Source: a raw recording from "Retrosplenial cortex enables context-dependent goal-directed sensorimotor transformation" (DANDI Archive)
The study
Thirsty head-fixed mice learn to lick for water within 1 s of a brief whisker deflection, but only during one of two background noises, which alternate every 20 trials; licking after a tone is always rewarded. The authors ask how context changes the flow of cortical activity from sensation to movement.

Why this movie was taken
It is one of many sessions, in calcium-indicator mice and calcium-insensitive controls; this excerpt was not chosen for its content. Awake mouse RD054, left dorsal cortex, widefield through the skull; single cells are not resolved. GCaMP6f in layer 2/3 excitatory neurons (line inferred): brighter means more population calcium, but blood volume also alters brightness, uncorrected here. One dF/F panel, each pixel's 25th percentile subtracted, -3.4% black to +3.2% white. Anterior right, lateral up, midline along the bottom; top right corner outside the brain. Approximate positions (x from left, y from top, %): whisker S1 (36,42), whisker M1/M2 (70,81), tongue/jaw M1 (74,52), retrosplenial (43,90). Pink noise, whisker unrewarded. Whisker deflection 2.9 s; no-stimulus trials 16.7 and 25.5 s; no lick responses; other movements unlisted. 200 frames, 0.15 s each (15 averaged), 0-29.85 s; lightly smoothed.

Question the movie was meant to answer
Does cortical fluorescence change around the whisker deflection or at other times, and where?

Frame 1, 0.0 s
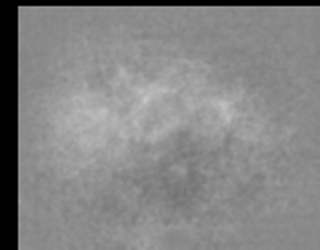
The left dorsal cortex of an awake mouse is filmed here as a sheet of connected areas, with GCaMP6f in layer 2/3 excitatory neurons (inferred line) reporting their pooled calcium. A whisker deflection normally drives brainstem and thalamus, then whisker S1, whose layer 2/3 cells project to secondary somatosensory cortex and frontal whisker M1/M2. When the mouse has learned to respond, activity can go on to recruit tongue and jaw motor cortex for licking. Here pink noise marks the context in which the deflection earns nothing, so the test is whether the sensory response at 2.9 s still appears, and how far it spreads without a lick.

Before any stimulus, the cortex is quiet but not uniform. Most areas lie close to their own low reference level, while whisker S1, more posterior cortex and a patch near tongue/jaw M1 are slightly raised. Medial cortex between S1 and whisker M1/M2 is slightly lower, and whisker M1/M2 and retrosplenial cortex show no clear elevation. This weak lateral–medial difference probably reflects ongoing spontaneous or movement-related activity, although uncorrected blood volume could also produce it, particularly along the thin, vessel-like streaks. One frame cannot separate these.

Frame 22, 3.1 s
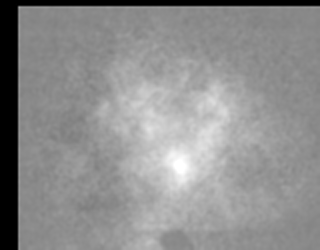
Calcium peaks in cortex between whisker S1 and whisker M1/M2, but this event probably began too early to be a whisker response. The focus, from its position limb or trunk sensorimotor cortex, had already risen about 2% in the 0.15 s bin that contains the deflection; it eased at 3.0 s and returned at 3.1 s. In two other mice licking in this task, whisker S1 rose mainly in the next bin. Here whisker S1 stays at or below its level just before the deflection, and whisker M1/M2 does not increase. By 3.1 s activity also reaches tongue/jaw S1 (about 1.4%) and the anteromedial border of whisker S1, later rises to which whisker input or a startle may have contributed. A body movement or spontaneous event explains the focus better, and no lick followed.

Ongoing activity was already large. S1 and its posterior surroundings dipped at 0.6–1.1 s, probable visual cortex surged at 1.5 s, and whisker S1 peaked near 1.8% at 2.2 s while orofacial sensory cortex dipped, before activity became nearly even at 2.7 s. The midline vessels stay bright from 0.9 s, as they do with licking in a calcium-insensitive mouse, so this mouse may already have been moving.

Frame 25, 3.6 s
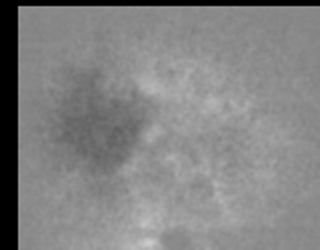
Activity shifts between areas as the event around the deflection subsides. The medial sensorimotor focus and the tongue/jaw S1 band weaken by 3.3 s, while a compact site just anteromedial to whisker S1 peaks, then fades by 3.6 s. Calcium there peaks about 0.4 s after the deflection, later than expected for the first thalamic volley (tens of milliseconds, plus GCaMP6f's rise). It may instead reflect recurrent activity or feedback from whisker or body movement. Whisker S1 itself adds no clear response, and whisker M1/M2 shows no strong rise, so there is no clear frontal spread.

Posterior-lateral cortex starts falling at 3.5 s. By 3.6 s a broad dip covers whisker S1 and probably visual or parietal cortex, with a sharp anterior border. Retrosplenial cortex looks slightly raised, but the midline beside it has been bright since 0.9 s, so this need not be calcium. Withdrawn excitation or recruited inhibition could lower layer 2/3 firing while residual calcium clears. A similar dip preceded the stimulus, so this may be an ongoing fluctuation. The abrupt spread favours calcium, though blood volume could contribute.

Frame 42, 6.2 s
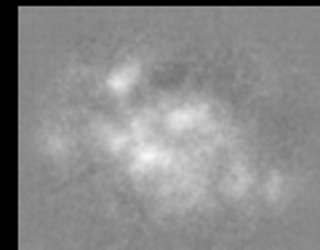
The cortex keeps generating large activity patterns with no task stimulus, which strengthens the view that ongoing activity contributed to the earlier dip. After the posterior dip recovers, calcium rises along medial posterior cortex, probably parietal and retrosplenial, between 4.2 and 4.8 s, while orofacial sensory cortex stays low. A focus anterolateral to whisker S1, probably face cortex, is bright at 5.3 s. Within 0.15 s it gives way to a stronger one just behind and medial to whisker S1, probably posterior S1 or parietal cortex, and by 5.7 s a broad dip covers S1 and tongue/jaw S1.

By 6.2 s much of this region has rebounded. Foci appear at whisker S2, anterior to whisker S1 and medial to it, probably including limb and trunk cortex, with weaker rises near whisker M1/M2 and further forward. A whisking, limb or postural movement could recruit these areas together through sensory feedback and corticocortical loops, but a spontaneous event could too. More than 3 s after the deflection, a direct whisker response is unlikely. Reversal within about half a second favours calcium over blood volume.

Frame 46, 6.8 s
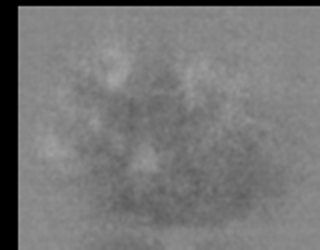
The broad rebound narrows to one strong medial site, then gives way to widespread low activity. From 6.2 to 6.5 s, calcium peaks between whisker S1 and whisker M1/M2, in probable limb and trunk sensorimotor cortex, while the anterior and lateral foci weaken. This is close to the site that rose after the deflection. Its strong return without a task stimulus strengthens a movement-related or spontaneous explanation for that earlier event, although whisker input could still have contributed.

The medial site fades by 6.6 s, and by 6.8 s a dip covers medial frontal cortex, including whisker M1/M2, and much of S1. Weak signal remains laterally, posteriorly and in a remnant of the medial focus. The fast fall fits a near-synchronous drop in layer 2/3 firing, since GCaMP6f decays within a few hundred milliseconds. Inhibition or withdrawn excitation could cause it; rising blood volume after the burst may deepen the dip.

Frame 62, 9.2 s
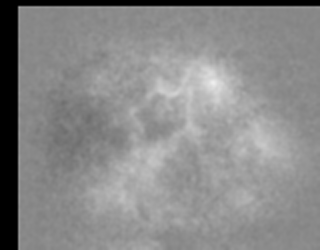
The cortex alternates between local activation and broad quiet, then orofacial sensory cortex switches on abruptly, again with no task stimulus. At 7.2 s layer 2/3 calcium peaks lateral to whisker S1, at probable whisker S2, with weaker medial sensorimotor and tongue/jaw foci. By 8.0 s it is concentrated in and anteromedial to whisker S1. Each rise gives way to a dip in medial sensorimotor cortex, and by 8.7 s the second has spread over S1 and tongue/jaw cortex. Shared loss of excitatory drive could produce this.

From 8.7 to 8.9 s calcium jumps by nearly 2% just lateral to tongue/jaw S1, probably in mouth cortex, while S1 and limb cortex are still low. By 9.2 s this focus has shifted slightly forward, and further rises appear more anteriorly and along medial cortex toward retrosplenial, while posterior S1 and probable visual cortex stay low. An orofacial movement without a lick response is plausible, but spontaneous activity could also do it. The reversal favours calcium, yet branching vessels around S1 brighten from 9.0 s, as in a calcium-insensitive mouse during licking, so lower blood volume or slight brain motion also contributes there.

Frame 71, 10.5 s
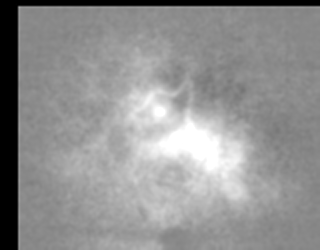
The cortex moves from broad, shifting activation to an intense sensorimotor event, still with no task stimulus. The mouth-cortex signal fades by 9.3 s; limb cortex between S1 and whisker M1/M2 brightens briefly at 9.4 s, and a posterior-lateral, probably visual, focus peaks at 9.6 s. By 9.9 s calcium is raised medially to whisker S1 and across medial cortex, the most widespread activation so far. Most of this subsides by 10.2 s, leaving a weak band between S1 and whisker M1/M2.

By 10.5 s that band reaches the display's upper limit over a larger area than any earlier focus, in probable limb sensorimotor cortex. It extends to the edge of whisker M1/M2, while a separate compact focus lights up just anterior to whisker S1, probably in a face or limb map. Mouth cortex lateral to tongue/jaw S1 stays low. These separated foci suggest a limb or whisking movement recruiting linked sensory and motor maps, though movement is not seen and a spontaneous burst remains possible. Growth within 0.3 s in a compact region away from the vessels and midline favours calcium; the bright branching lines are probably vessels.

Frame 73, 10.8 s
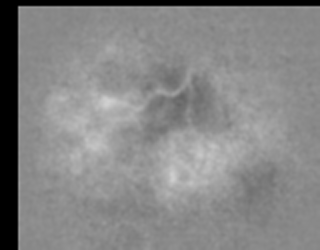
The sensorimotor burst collapses within about 0.3 s, leaving weaker, redistributed activity that includes whisker S1. Probable limb cortex fades sharply by 10.7 s, and the compact site anterior to whisker S1 goes from one of the brightest spots to below its reference level by 10.8 s, part of a dip reaching tongue/jaw S1. That speed fits a near-synchronous stop in layer 2/3 firing followed by GCaMP6f decay. Recruited inhibition or the end of a movement's sensory feedback could cause it, and the burst's blood-volume response may deepen the dip.

The remaining medial signal now lies closer to the midline, where calcium has risen modestly, so it is not simply the old focus decaying. Whisker S1 rises to about 1.4%, and another focus appears behind it, probably in posterior S1 or parietal cortex. Whisker S1 is therefore activated with no deflection. Activity may have spread along corticocortical connections, but separate drive to these areas is equally possible. Cortex near whisker M1/M2 falls, with a dip just anterolateral to it, so frontal whisker cortex does not sustain the event.

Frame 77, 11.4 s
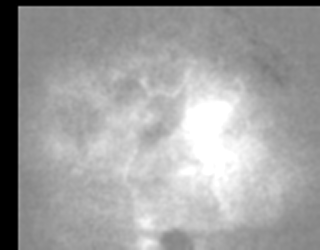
The cortex falls into a deeper trough, then launches its most extensive event so far, again with no task stimulus. By 11.1 s the medial signal has gone and the dip spans cortex anterior and medial to whisker S1, so any medial spread was brief. Calcium returns first from tongue/jaw S1 to cortex just lateral to tongue/jaw M1 at 11.3 s. By 11.4 s it exceeds the display limit between tongue/jaw S1 and M1 and reaches medially, probably across mouth and forelimb sensorimotor maps, with a weaker rise into whisker M1/M2.

A sudden orofacial or forelimb movement is the likeliest trigger, since adjoining sensory and motor maps rise together and the midline brightens again, as it does with licking in a calcium-insensitive mouse. In that mouse frontal cortex and the midline also brighten by 1–6% within 0.15 s, so speed alone does not prove calcium here. The intense core, away from vessels and midline, is still probably layer 2/3 firing amplified by recurrent excitation; the rises near whisker M1/M2 and retrosplenial cortex are less certain. Whisker S1 rises only modestly, which argues against whisker input as the main driver.

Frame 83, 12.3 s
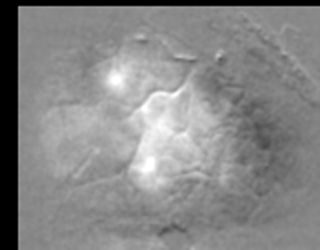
The cortex passes from the mouth–forelimb burst into a second, more posteromedial sensorimotor burst, again with no task stimulus. The first shifts medially and fades over 11.6–11.7 s. A compact site lateral to whisker S1, at probable whisker S2, switches on at 11.6 s and stays active through 12.3 s. That persistence outlasts GCaMP6f decay, so firing there is probably sustained. A site medial to whisker S1, probably trunk or hindlimb cortex, emerges at the same time. Further foci join it at 12.0 s and merge across limb cortex by 12.2 s, while far frontal cortex dips.

By 12.3 s the limb burst has weakened, leaving the medial site strongest. Relief-like edges sharpen from 12.0 s along vessels and also along the border outside the brain, so the whole preparation has shifted slightly and stays displaced. Body or limb movement, with sensory feedback, therefore becomes likelier, though displacement also contaminates fine detail.

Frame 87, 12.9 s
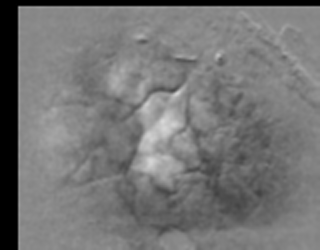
Limb sensorimotor cortex fires once more, then subsides. At 12.4 s calcium surges past the display limit in a band joining the medial trunk or hindlimb site to more anterolateral limb cortex, so the lull at 12.3 s was brief. The band shrinks toward its medial end by 12.6 s and keeps fading, while the whisker S2 site declines too. This stepwise decay, slower than the collapse near 10.8 s, suggests firing tapers off, perhaps as a movement and its sensory feedback weaken, although the preparation has not yet moved back.

By 12.9 s a dip includes whisker M1/M2 and extends around the remaining limb signal, while posterior, probably visual, cortex stays faintly raised. Vessels that were bright from about 9 s now darken progressively. Arterial dilation following the bursts since 11.4 s would absorb more light and could do this, so blood volume probably deepens the dip. Paired bright and dark edges at the large vessel beside S1 mean displacement also contributes.

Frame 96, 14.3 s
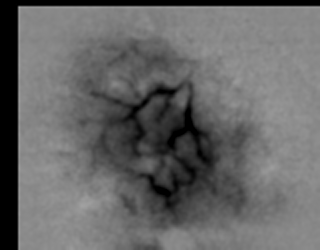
Limb and trunk cortex is active once more, and then a blood-volume response probably dominates. By 13.2 s calcium rises again in the medial trunk or hindlimb site and in the whisker S2 site lateral to S1. The lateral site fades by 13.5 s, while the medial peak moves slightly anteromedially and stays strong to 13.8 s. Firing there is probably sustained by continuing movement or recurrent excitation. Relief-like edges fade over the same period, so the preparation is settling back, as if a movement were ending.

Between 13.8 and 14.1 s the medial signal collapses, and by 14.3 s a deep dip covers limb cortex and whisker S1. Branching vessels over this recently active cortex blacken and look broader, after darkening gradually for about 1.5 s, and are darkest about 2 s after the strongest limb bursts. This fits neurovascular coupling: arteries dilate and the added haemoglobin absorbs light. A calcium-insensitive mouse shows the same blackened vessels after licking starts. Falling calcium probably contributes, but the dip cannot be read as neuronal silence.

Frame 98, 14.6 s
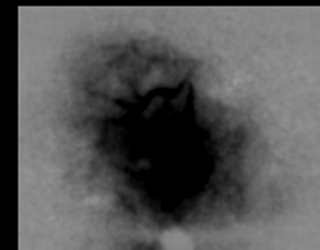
Blood volume now probably dominates the signal across limb sensorimotor cortex, as the response spreads from pial vessels into the tissue between them. At 14.3 s the vessels were the darkest structures. By 14.4 s the cortex between their anterior and medial branches darkens too, and by 14.6 s the dip extends posterolaterally to the border of whisker S1, hiding most branches below the display's lower limit. Dilating arterioles and filling capillaries would add haemoglobin throughout this tissue. The core overlies the cortex that burst most strongly at 12.2–13.8 s, as neurovascular coupling predicts.

A calcium-insensitive mouse shows the same sequence after licking: vessels blacken, then tissue falls by about 2–3% within half a second. Blood volume can therefore produce a fall this fast and deep, although a simultaneous drop in layer 2/3 calcium would add to it. Shallower dips cover cortex lateral to S1, tongue/jaw M1 and whisker M1/M2, while far frontal and posterior cortex stay closer to reference. This regional pattern, without paired bright and dark edges, argues against a lighting change or displacement. Firing in the core cannot be judged.

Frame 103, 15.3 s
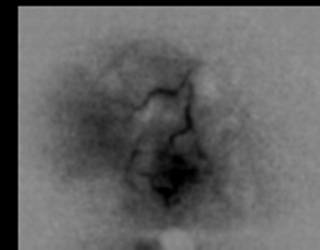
Layer 2/3 activity probably returns while the blood-volume response persists. The dip deepens and spreads until 14.8 s, then its core contracts but stays deep through 15.2 s, while its shallower part extends farther behind whisker S1. Within the next 0.15 s, tissue at the S1 border rises by at least 2% and most limb cortex recovers toward reference, yet the pial vessels stay dark. A calcium-insensitive mouse took about a second to recover from a similar dip. Near-synchronous renewed firing, raising GCaMP6f calcium against lingering absorption, is therefore likelier than blood clearing.

If so, reduced calcium was also part of the dip, although display clipping hides how much. At 15.3 s the deepest remnant covers the medial trunk or hindlimb site that stayed active longest, where firing may remain low or absorption may be greatest. A shallower dip persists posteromedial to whisker S1, probably in posterior S1 or parietal cortex. With no task stimulus, the trigger is unknown.

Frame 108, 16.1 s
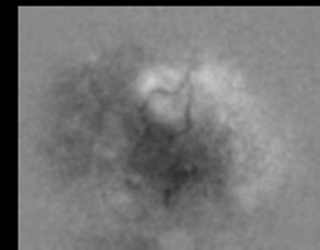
Layer 2/3 activity rebuilds in face and mouth cortex while limb cortex stays low, again with no task stimulus. A small focus just anterior to whisker S1 appears at 15.5 s. From 15.8 s calcium rises around it and across probable face–mouth sensory cortex. By 16.1 s it peaks anterolateral to S1 and just lateral to tongue/jaw S1, with a weaker arc past tongue/jaw M1 toward whisker M1/M2. Facial movement is a plausible trigger, but a spontaneous event is not excluded.

Limb cortex next to S1 darkens again by 15.8 s, so the recovery at 15.3 s was brief there. Its sharp border with the active face area suggests lower firing, perhaps through withdrawn drive or inhibition, on top of remaining absorption. Meanwhile the pial vessels pale gradually and the medial core lightens, as expected if arteries constrict and excess blood drains, though rising fluorescence around the vessels also contributes. Whisker S1 sits at the edge, without a clear focus of its own.

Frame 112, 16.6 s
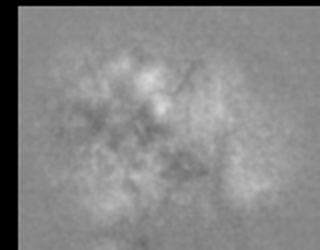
Activity moves from face cortex into a distributed network while the limb-cortex dip lifts, still with no stimulus. At 16.2 s the dip extends farther across S1 as the lateral face focus weakens. By 16.4 s calcium rises at two distant medial sites, one just anterior to whisker M1/M2 and one posterior, probably parietal–retrosplenial or medial visual cortex. In mice, medial frontal and these posterior areas are reciprocally connected, so direct exchange or shared thalamic or arousal-related drive could link them. Rough simultaneity cannot separate these.

Face activity narrows to a compact site anterior to whisker S1, then a second, more lateral focus reappears by 16.6 s; whisking or facial movement could drive both. Limb cortex recovers patchily over 0.4 s, too fast for blood clearance alone, so firing probably resumes there while fading pial vessels show absorption easing. The no-stimulus trial at 16.7 s therefore begins with cortex already active.

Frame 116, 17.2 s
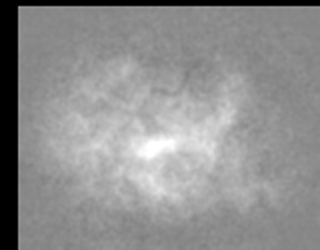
The no-stimulus trial brings a strong limb-cortex burst, so activity of this size does not need a whisker deflection. The focus lies between whisker S1 and whisker M1/M2, but about 1 mm posterolateral to the site that peaked around the deflection. It is therefore a neighbouring part of the limb or trunk map, comparable in size rather than a repeat of that event.

Medial frontal cortex just anterior to whisker M1/M2 leads. It peaks at 16.8–17.0 s while the face foci fade, then drops by 17.1 s as probable limb sensorimotor cortex climbs from a faint band past the display limit by 17.2 s. Weaker activity extends through tongue/jaw S1 and around the medial side of limb cortex. This order would fit premotor activity preceding a limb movement, whose sensory feedback and recurrent excitation then drive limb cortex; a spontaneous travelling event is also possible. Whisker S1 rises only diffusely, and retrosplenial cortex stays low. Compact growth within 0.3 s favours calcium over blood volume.

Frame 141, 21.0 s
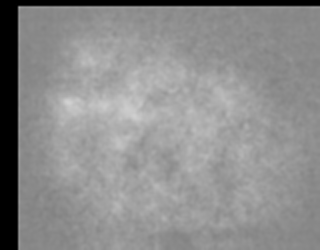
The limb burst is sustained, then whisker S1 activates more strongly than at any earlier time, with no deflection. At 17.9 s calcium remains high in limb cortex, with more signal medially, probably over trunk cortex, and in posterior S1 and probable visual cortex. By 18.5 s limb cortex is back near reference while activity gathers posterior-laterally. From 18.6 to 19.1 s a compact focus in and just anterior to whisker S1 reaches about 2.8%, and whisker S1 as a whole about 2%. Self-generated whisking could drive it, as could a spontaneous event. Only shallow dips follow, without the deep vascular blackening of 14.3 s; this event was briefer, so it may have recruited less blood flow.

The medial site that was active around the deflection brightens briefly at 19.6 s. A focus between tongue/jaw S1 and M1 appears at 19.8 s without a lick response, plausibly from orofacial movement. By 20.4 s the strongest site is just anteromedial to whisker S1, near the border site that rose after the deflection, so its activity then need not have been stimulus-driven. By 21.0 s activity is diffuse, with modest foci in probable visual cortex and near whisker S1.

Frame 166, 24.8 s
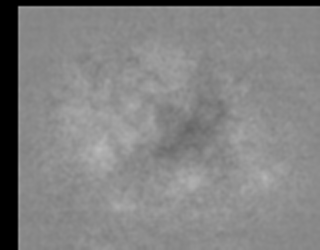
With no task stimulus, sensory cortex including whisker S1 activates again, so an S1 calcium rise alone cannot identify a whisker response. At 21.1 s a compact focus lights up in whisker S1. By 21.6 s, layer 2/3 calcium rises in probable trunk or hindlimb cortex, extending medially, while face cortex dips. By 22.2 s a band joins this site through whisker S1 to probable S2 or auditory cortex, alongside a separate tongue/jaw S1 arc. Whisking with postural movement could drive these areas together, as could a spontaneous event.

The band fades by 22.5 s, when the strongest signal is a medial site behind whisker M1/M2, at the position that was active around the deflection. Its return here weakens a whisker-specific reading of that event. Activity then rebuilds at the anterior border of S1 by 23.6 s and broadens across tongue/jaw S1 and limb cortex by 24.1 s. By 24.8 s limb cortex has dipped, with modest foci remaining in probable parietal cortex, medially and in medial frontal cortex. Falling calcium and blood volume could both contribute to the dip, but there is no branching vascular pattern as at 14.3 s.

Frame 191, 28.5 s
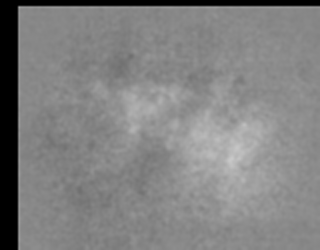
Without a whisker deflection or a lick, sensory cortex activates in two waves, and frontal motor cortex becomes the strongest site only after the second. From 25.2 to 25.4 s, just before the no-stimulus trial, layer 2/3 calcium rises together in probable visual and parietal cortex and in whisker S1, while frontal cortex stays low. By 25.9 s activity covers most of dorsal cortex, including tongue/jaw S1 and whisker M1/M2, as arousal or movement could cause.

Activity then contracts to the anteromedial border of S1, peaking there at 26.1–26.2 s. By 27.0 s whisker S1 and posterior cortex have dipped below reference, so the first wave has ended except for a weak border and face signal. The border rises again at 27.4–27.6 s, and from 27.9 s an area between tongue/jaw M1 and whisker M1/M2 joins it. By 28.5 s that frontal site is the strongest, while S1, posterior and medial cortex fall. This second sequence runs from the S1 border to frontal motor cortex over about 1 s. Spontaneous whisking or orofacial movement, engaging connected sensory and motor maps, probably explains it, but an internally generated wave is possible.

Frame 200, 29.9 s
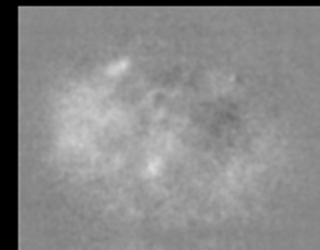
The frontal activity ends without a lick, and excitation restarts mainly in posterior sensory cortex and whisker S1. By 28.8 s layer 2/3 calcium has dropped across S1 and posterior cortex, leaving only a weak frontal remnant. At 28.9 s small foci return anteromedial and posteromedial to whisker S1. Probable visual cortex and whisker S1 then rise together from 29.1 s, S1 reaching about 1.5% at 29.6–29.7 s with no deflection. By 29.9 s this signal has eased, while compact foci stand out lateral to S1, at probable whisker S2, and medially in probable trunk or hindlimb cortex. Cortex just behind tongue/jaw M1 dips. Arousal or movement could drive these separate areas, as could spontaneous activity.

Fluorescence therefore did change around the whisker deflection, mainly in sensorimotor cortex outside whisker S1, but the main focus had already appeared in the bin containing the deflection, and comparable or larger events occurred without one. This single trial cannot isolate a whisker response from ongoing activity; that needs averaging across trials, movement tracking and blood-volume controls.

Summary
Layer 2/3 excitatory cells in connected sensory and motor maps fire together in brief bursts, which GCaMP6f reports as rises and dips lasting a fraction of a second. Cortex was already fluctuating before the 2.9 s deflection, with whisker S1 itself raised at 2.2 s. A focus in probable limb or trunk sensorimotor cortex appeared in the bin containing the deflection and peaked again at 3.1 s, when tongue/jaw S1 and the border of whisker S1 also rose; all subsided by 3.6 s. Without any task stimulus, mouth cortex beside tongue/jaw S1 activated at 8.9–9.2 s and limb cortex at 10.5 s. Mouth and forelimb cortex burst at 11.4 s, followed by limb and trunk bursts at 12.0–13.8 s. Displacement of the preparation during these bursts makes movement likely. From 14.1 s vessels and then limb cortex darkened, probably through increased blood volume plus falling calcium, with partial recovery from 15.3 s. Face cortex was active at 16.1–16.6 s, limb cortex burst again at 17.2 s, and whisker S1 was most active at 18.6–19.1 s. Sensory activity at 25.4 s and again at 27.6 s preceded frontal activity at 28.5 s. It ended in probable visual cortex with compact lateral and medial foci (29.9 s).

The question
Partly. Fluorescence changed around the deflection, mostly between whisker S1 and whisker M1/M2, but that focus rose about 2% in the bin containing the deflection, one bin before S1 responds in two other mice, so it probably was not driven by the whisker. By 3.1 s tongue/jaw S1 and the anteromedial border of S1 had risen too. Whisker S1 did not exceed its level just before the deflection, and whisker M1/M2 showed no clear increase. The movie answers clearly that fluorescence also changes at other times: comparable or larger events occurred at 6.3, 10.5, 11.4, 12.4 and 17.2 s, and S1 itself activated at 18.7, 21.1 and 29.6 s, all without deflection. One trial therefore cannot attribute the response to the whisker, or show an effect of context. Displacement at 12–13.8 s, blood volume near 14–15 s, and rapid brightening of the midline and frontal cortex, which a calcium-insensitive mouse also shows during licking, further limit interpretation.

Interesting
1. Pial vessels over active cortex were bright from about 9 s, turned dark from 12.3 s and were darkest at 14.1–14.3 s, about 2 s after the strongest limb bursts; the tissue between them followed. A calcium-insensitive mouse shows bright vessels with licking, then blackened vessels and a 3% dip. This is probably movement-linked functional hyperaemia, with part of the dip here due to lower calcium. Fairly sure. Test with interleaved haemoglobin-sensitive illumination.

2. A compact site at probable whisker S2 and a medial trunk or hindlimb site were active together at 6.2, 7.1, 11.6–12.6, 13.2 and 29.9 s, and they covary through the rest of the clip beyond the overall signal, unlike S2 with whisker S1. They could be matching body maps in primary and secondary somatosensory cortex, linked by corticocortical connections or shared thalamic input. Moderate confidence in the pairing, low in the maps, since areas are assigned by position. Test by mapping limb and trunk responses and silencing one site.

3. Medial frontal cortex peaked at 16.8–17.0 s, just before the 17.2 s limb burst. This could be premotor activity before a self-initiated movement, or a travelling spontaneous event. Low confidence from one sequence. Test by aligning many bursts to limb and whisker video, then inhibiting medial frontal cortex optogenetically.

